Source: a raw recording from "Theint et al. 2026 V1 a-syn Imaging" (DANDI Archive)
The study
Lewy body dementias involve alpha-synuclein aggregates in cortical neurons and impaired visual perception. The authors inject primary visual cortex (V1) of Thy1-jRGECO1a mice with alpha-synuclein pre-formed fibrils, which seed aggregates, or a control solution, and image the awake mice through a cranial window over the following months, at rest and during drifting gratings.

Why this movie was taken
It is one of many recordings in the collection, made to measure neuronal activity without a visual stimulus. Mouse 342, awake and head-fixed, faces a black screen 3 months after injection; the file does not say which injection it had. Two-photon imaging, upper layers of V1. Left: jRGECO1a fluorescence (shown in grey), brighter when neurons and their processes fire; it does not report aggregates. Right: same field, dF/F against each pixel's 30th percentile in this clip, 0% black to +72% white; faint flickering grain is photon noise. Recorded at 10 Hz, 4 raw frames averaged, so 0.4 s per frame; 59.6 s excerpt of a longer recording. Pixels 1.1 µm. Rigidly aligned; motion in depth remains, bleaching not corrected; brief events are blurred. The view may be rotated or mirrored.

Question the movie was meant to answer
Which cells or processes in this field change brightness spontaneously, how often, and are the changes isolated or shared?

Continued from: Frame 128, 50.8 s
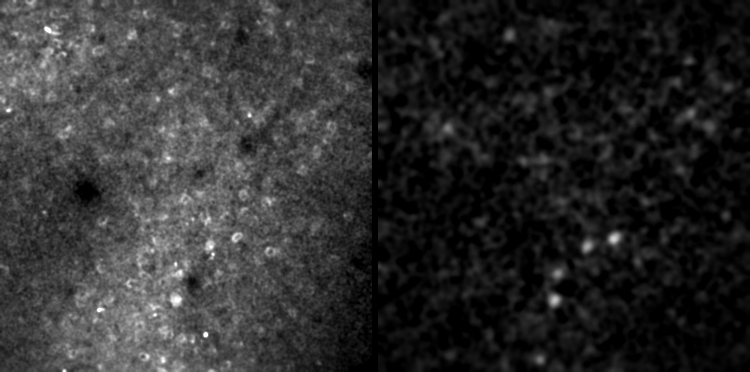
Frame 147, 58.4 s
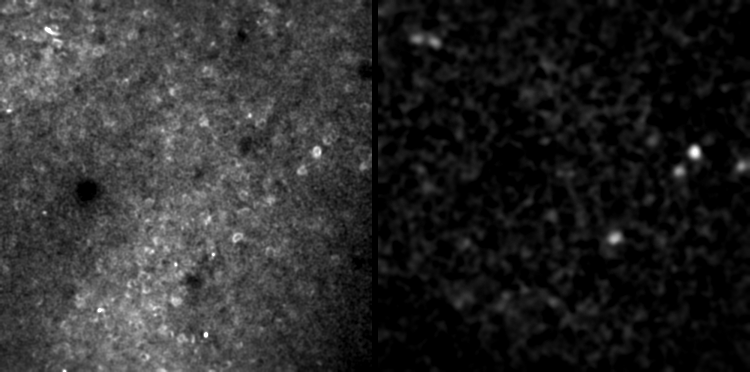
The network passes from a widespread group of active neurons, through near silence, to strong firing concentrated on the right. At 52.0 s the four cells around the lower vessel have faded, and about seven widely separated somata are up instead, strongest just above and right of the large vessel, with a modest neuropil rise. Nearly all are near baseline by 53.2 s. Outlines change little, so brief shared input or coincident private bursts are likelier than a depth shift.

At 54.0 s the neuropil dips below baseline and no soma stands out; it rebounds at 54.4 s, and three separated somata fire at 54.8 s. By 57.2 s a right-hand soma exceeds the dF/F scale. It remains bright, with a visible dark nucleus, at 58.4 s, fitting prolonged firing. An adjacent ringed cell, raised alone at 54.4 s, is up with it only at 57.6 s, so the pair overlaps but does not fire as one.

The filled soma below the lower vessel, raised at 56.0–56.4 s and again at 57.2 s, now looks less like a plane effect. The ringed soma above and right of that vessel rises from 57.2 to 58.4 s, probably a third burst. A ringed soma beside the elongated body also brightens at 58.4 s.

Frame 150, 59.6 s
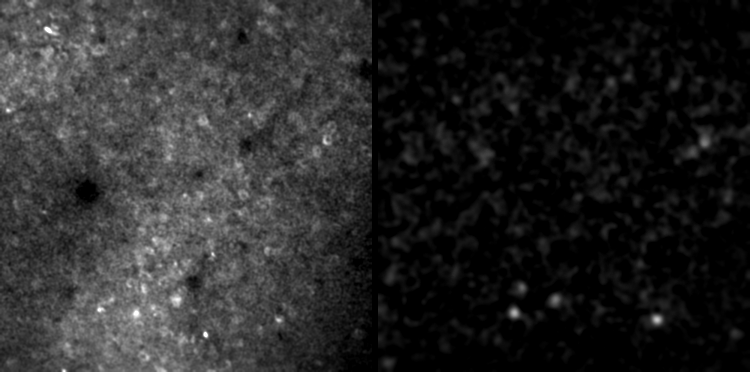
Firing passes from the right-hand group to neurons around the lower vessel, as one cell's processes light up with its soma. At 58.8 s the neuropil falls below baseline while the right-hand soma and its lower-left neighbour stay bright. The soma dims slightly by 59.2 s as its upper-right neighbour brightens, the pair's second overlap in two seconds, and is nearly down by 59.6 s.

The soma just below the lower vessel brightens strongly at 59.2 s, with a thin process raised toward the lower left and a fainter one on the other side, probably dendrites carrying calcium from back-propagating spikes. Its outline was already visible, and by 59.6 s it keeps a dimmer remnant, strengthening the case for its repeated firing. A soma to its lower left follows the same course, so brief local shared input is plausible. Another to the lower right is still climbing.

The ringed soma above and right of that vessel lost its signal in one step at 58.8 s. Outlines stay stable and it had climbed for over a second, so its third burst was probably real and simply cleared quickly.

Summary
Excitatory neurons in upper V1 take turns firing in brief bouts: spikes admit calcium, jRGECO1a brightens, and clearance leaves a typical soma about 40% of its peak after 0.4 s and 15% after 0.8 s. This agrees with the fast decay reported for these mice (PMC6181368). With no grating, recurrent input and arousal probably drive the firing. Usually about five cells are clearly raised at once. A ringed soma brightens almost alone at 8.8 s, others at 20.8, 22.4 and 23.6 s, and small groups at 24.8, 33.2, 48.4 and 58.4 s. About 15 or more rise together at 5.6, 12.4, 14.8 and 19.2 s. Near-silent moments occur at 6.4, 20.4, 30.0, 45.6 and 54.0 s.

The neuropil sometimes lifts with several somata. At 10.4, 12.4, 19.2 and 41.6 s cell outlines change unusually strongly, so movement in depth probably contributes. The quick collapses that follow do not argue against firing, because grating-driven lifts in this mouse vanish as fast. The lift at 32.8 s, the slow fall at 16.8–18.4 s and the dip and recovery at 45.2–46.8 s come with stable outlines and are better candidates for shared input. At the end, the soma below the lower vessel fires strongly at 59.2 s with its probable dendrites, and three other lower somata are also raised at 59.6 s.

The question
The movie answers this partly. Scattered somata change most clearly, mostly singly or in small, changing groups. About 215 rises of more than 45% above the surrounding neuropil occur at about 105 places, just over half of which show only one; some will be cells entering the plane. No more than 2 s pass without such an event. A few cells recur: the right-hand soma about 13 times, the one below the lower vessel about 10 times, including 0.4, 10.4, 19.2, 24.8, 33.2, 50.8 and 59.2 s. Processes follow a soma clearly only at 59.2 s.

Shared changes occur, but depth motion makes the synchrony of the largest ones uncertain. Reliable rates would need cell traces with motion controls. Nothing here tests an alpha-synuclein effect.

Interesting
1. The right-hand soma and its upper-right neighbour are raised together about twice as often as shifting one trace in time predicts, for example at 31.6, 57.6 and 59.2 s. They could share local input or simply be in focus together. Confidence is low to moderate; the longer recording, with shuffled event times and a static reference channel, would test it.

2. The largest neuropil lifts often accompany plane changes, yet a few come with stable outlines. Movement may both displace tissue and raise arousal-linked input. Confidence is moderate; running and pupil recordings, with volumetric imaging, could separate the two.

3. Compact specks and the elongated body stay bright throughout, whereas the irregular body brightens and fades at the start with stable outlines, as a firing neuron would. The steady structures could be autofluorescent lipofuscin or indicator accumulated in lysosomes, which is known for jRGECO1a (PMC4846379, PMC6181368). I am fairly confident that they are not reporting firing, but unsure of their identity. Emission spectra and lysosomal or phosphorylated alpha-synuclein staining of the same field would help.

